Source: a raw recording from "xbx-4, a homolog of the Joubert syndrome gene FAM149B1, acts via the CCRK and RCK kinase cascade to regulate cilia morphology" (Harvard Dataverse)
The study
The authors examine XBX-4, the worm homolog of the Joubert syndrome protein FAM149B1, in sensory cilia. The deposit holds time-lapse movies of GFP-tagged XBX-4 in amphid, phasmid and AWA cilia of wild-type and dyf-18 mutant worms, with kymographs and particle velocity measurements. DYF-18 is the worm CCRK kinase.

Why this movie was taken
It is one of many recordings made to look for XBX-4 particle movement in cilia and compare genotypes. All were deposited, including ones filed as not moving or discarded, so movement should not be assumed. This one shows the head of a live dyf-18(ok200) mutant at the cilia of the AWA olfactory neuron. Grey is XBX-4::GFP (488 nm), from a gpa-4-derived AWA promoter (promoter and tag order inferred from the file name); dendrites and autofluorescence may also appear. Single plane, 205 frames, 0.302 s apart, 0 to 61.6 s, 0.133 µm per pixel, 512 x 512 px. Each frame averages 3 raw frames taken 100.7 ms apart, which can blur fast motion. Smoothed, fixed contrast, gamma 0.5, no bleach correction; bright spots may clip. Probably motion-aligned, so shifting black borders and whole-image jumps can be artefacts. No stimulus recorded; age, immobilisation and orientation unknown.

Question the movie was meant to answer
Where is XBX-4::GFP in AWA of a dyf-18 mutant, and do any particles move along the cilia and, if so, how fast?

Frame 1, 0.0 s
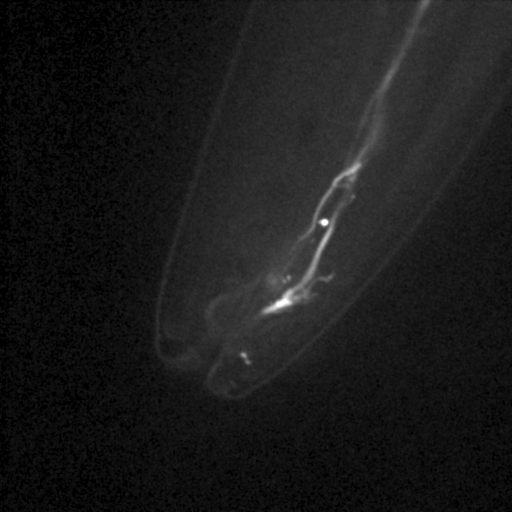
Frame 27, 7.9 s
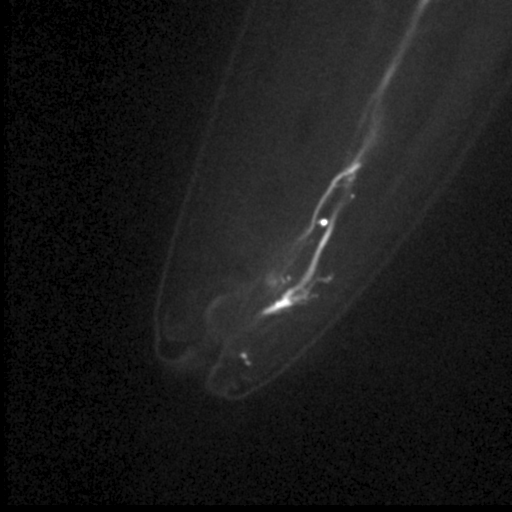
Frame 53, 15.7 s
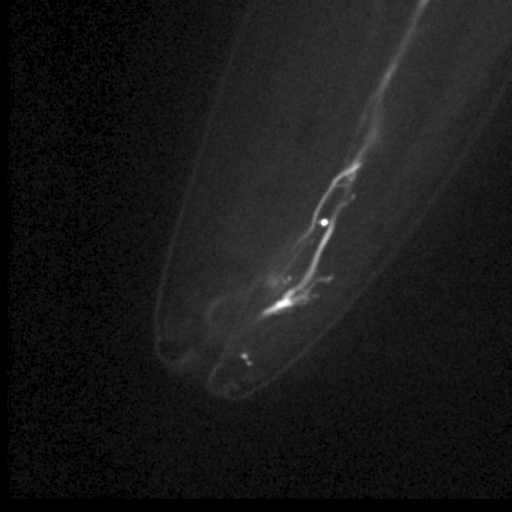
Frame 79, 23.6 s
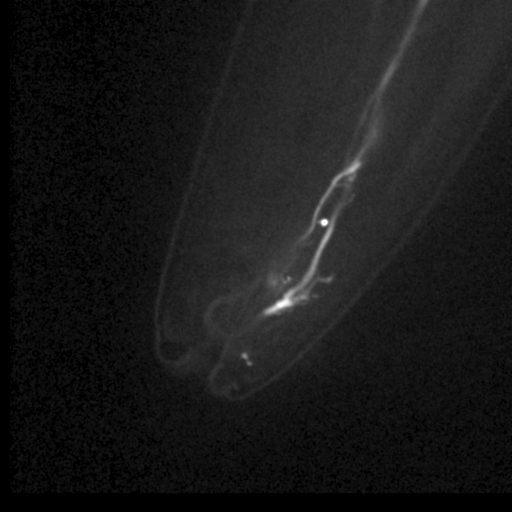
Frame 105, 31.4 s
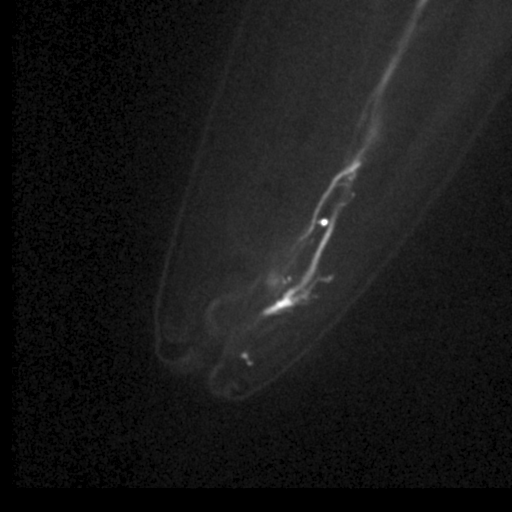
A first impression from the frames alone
XBX-4::GFP runs only one way, away from the nose, with no visible return traffic for a minute. The notes track about 11 to 16 faint particles along this process, all moving rearward, with a median near 1.7 µm/s; no convincing noseward particle was found. Cargo that arrives must normally be recycled, so a lasting one-way flow is unexplained. XBX-4 may ride one IFT direction and return by diffusion, return in particles too small to see, or leave through a track outside the focal plane. The receiving end at the fork does not visibly fill, so something must balance the arrivals or each particle carries little. Either way, directed XBX-4 movement persists without DYF-18.

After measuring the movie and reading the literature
One-way XBX-4 traffic is probably ordinary outbound transport
In one worm lacking the DYF-18 kinase, 13 tagged XBX-4 particles were counted moving rearward along a thin sensory process with almost none returning, most likely because the overgrown cilium is bent back so that rearward is outward, and because return particles are too dim to be seen in this movie.

What cannot be tested comes first. No movie here carries a marker for the ciliary base, tip, microtubule polarity or IFT, and the noseward part of this cilium is out of focus; my attempt to trace flow through it was inconclusive. The direction of transport is therefore inferred.

What is seen: in one process of one dyf-18 animal, 13 XBX-4::GFP events move away from the nose at about 1.7 um/s, with none on paths placed beside it. Noseward events number 0 to 2, depending on the speed assumed. The bead moves about 0.2 px per frame and neighbouring paths lack tracks, so motion alignment does not create them. Averaging three raw frames and smoothing cannot create tracks in one direction, but can blur and hide faint, fast returns; the single plane hides out-of-focus stretches, and the 61.6 s excerpt limits rare events. Injected return traffic became clear only at 40-50% of the rearward amplitude.

Sister movies suggest a plain reading. In dyf-18_007 the AWA cilium rises from a spiny base to a bend near the nose and runs back as a thin limb. Outbound against return events are 10 to 2, 14 to 0 and 25 to 5 on three stretches; dyf-18_028 gives 4 to 1 and 6 to 0. dyf-18_036 gives 2 to 2, so the pattern holds in 2 of 3 other mutants. Neither wild-type movie shows it. In a bent cilium, away from the nose means toward the tip. Base-like structures in the main movie lie 14-17 um from the nose, near the 11-15 um of the other five movies; the fork lies at 35 um. I put outbound transport in a bent-back cilium at about 72%.

Return traffic in 007 has 0.26 of the outbound amplitude and includes visible tracks; in the main movie the figure is 0.27 at most, close to noise. Such returns would be missed here, so the fork's failure to fill needs no special mechanism.

The rival, retrograde flow into a base at the fork (about 22%), has real support: the speed equals published retrograde dynein trains (PMC5331336), exceeds usual outbound rates (PMC3112216), and falls toward the fork, opposite to the trend in 007. It leaves the missing outbound trains unexplained.

The deposit already lists kymographs and velocities for XBX-4 in dyf-18 AWA cilia; the paper could not be opened. What may remain is XBX-4's outbound bias in two or three mutant animals, with cause and mechanism untested.

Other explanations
(a) Rearward is retrograde, tip to a base at the fork, about 22%. For: the fork is bright and adjoins the dendrite; 1.7 um/s equals the retrograde dynein trains of PMC5331336, which slow near the base, as here. Against: anterograde trains would be missing, although they dominate in 007 and 028; the fork is more than twice as far from the nose as any base in five other movies. Not excluded.
(b) Vesicle traffic outside cilia, or another neuron, about 5%. Against: tracks stop at the fork, dendrite shows none. AWA identity rests on a promoter inferred from the file name.
(c) Alignment or jitter, under 1%.
(d) Return truly non-particulate, about 12%, compatible with the main explanation. For: 0-2 noseward events. Against: returns in 007, and the detection limit.

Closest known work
Nearest opened: PMC5331336, retrograde dynein trains at about 1.7 um/s in C. elegans cilia by direction-filtered kymographs; small trains may not be discernible. Same: method, speed, the warning about dim trains. Differs: XBX-1, not XBX-4, and the two fluxes balance.
PMC3112216 (opened): anterograde about 0.75 (middle) and 1.2-1.3 um/s (distal), retrograde 1.1-1.35; resembles 007, slower than the main movie.
PMC9391949 (opened): DYF-18/DYF-5 loss elongates cilia, including an AWA architecture role; no transport.
PMC11593760 (opened): AWA IFT scored only in the proximal stalk; no XBX-4 seen in passages read.
PMC13126320 (opened): xbx-4 behaviour; no transport in passages read.
PMC8692433 (source): tried, not available.
Left as new, at most: an outbound-biased XBX-4 signal along bent AWA cilia in dyf-18 animals, which the unread source may already contain.

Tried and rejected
Jitter as cause (bead about 0.2 px, off-axis paths empty). Flow into the dendrite (none). Proven return traffic in the main movie (the 2.3 um/s bump overlaps controls; the block-shuffle null of 2.6 in a check was too lenient). Noseward hairpin trace in the main movie (inconclusive). dyf-18_036 (2 events each way). Wild-type outward bias: the 046 stalk peak of 20.4 at 1.3 um/s included whole-animal movement; with the late movement cut it is 13.1 out against 8.4 back and 2 events each way, so it is withdrawn as a repeat. 067 unresolvable (10.8 against 8.2).

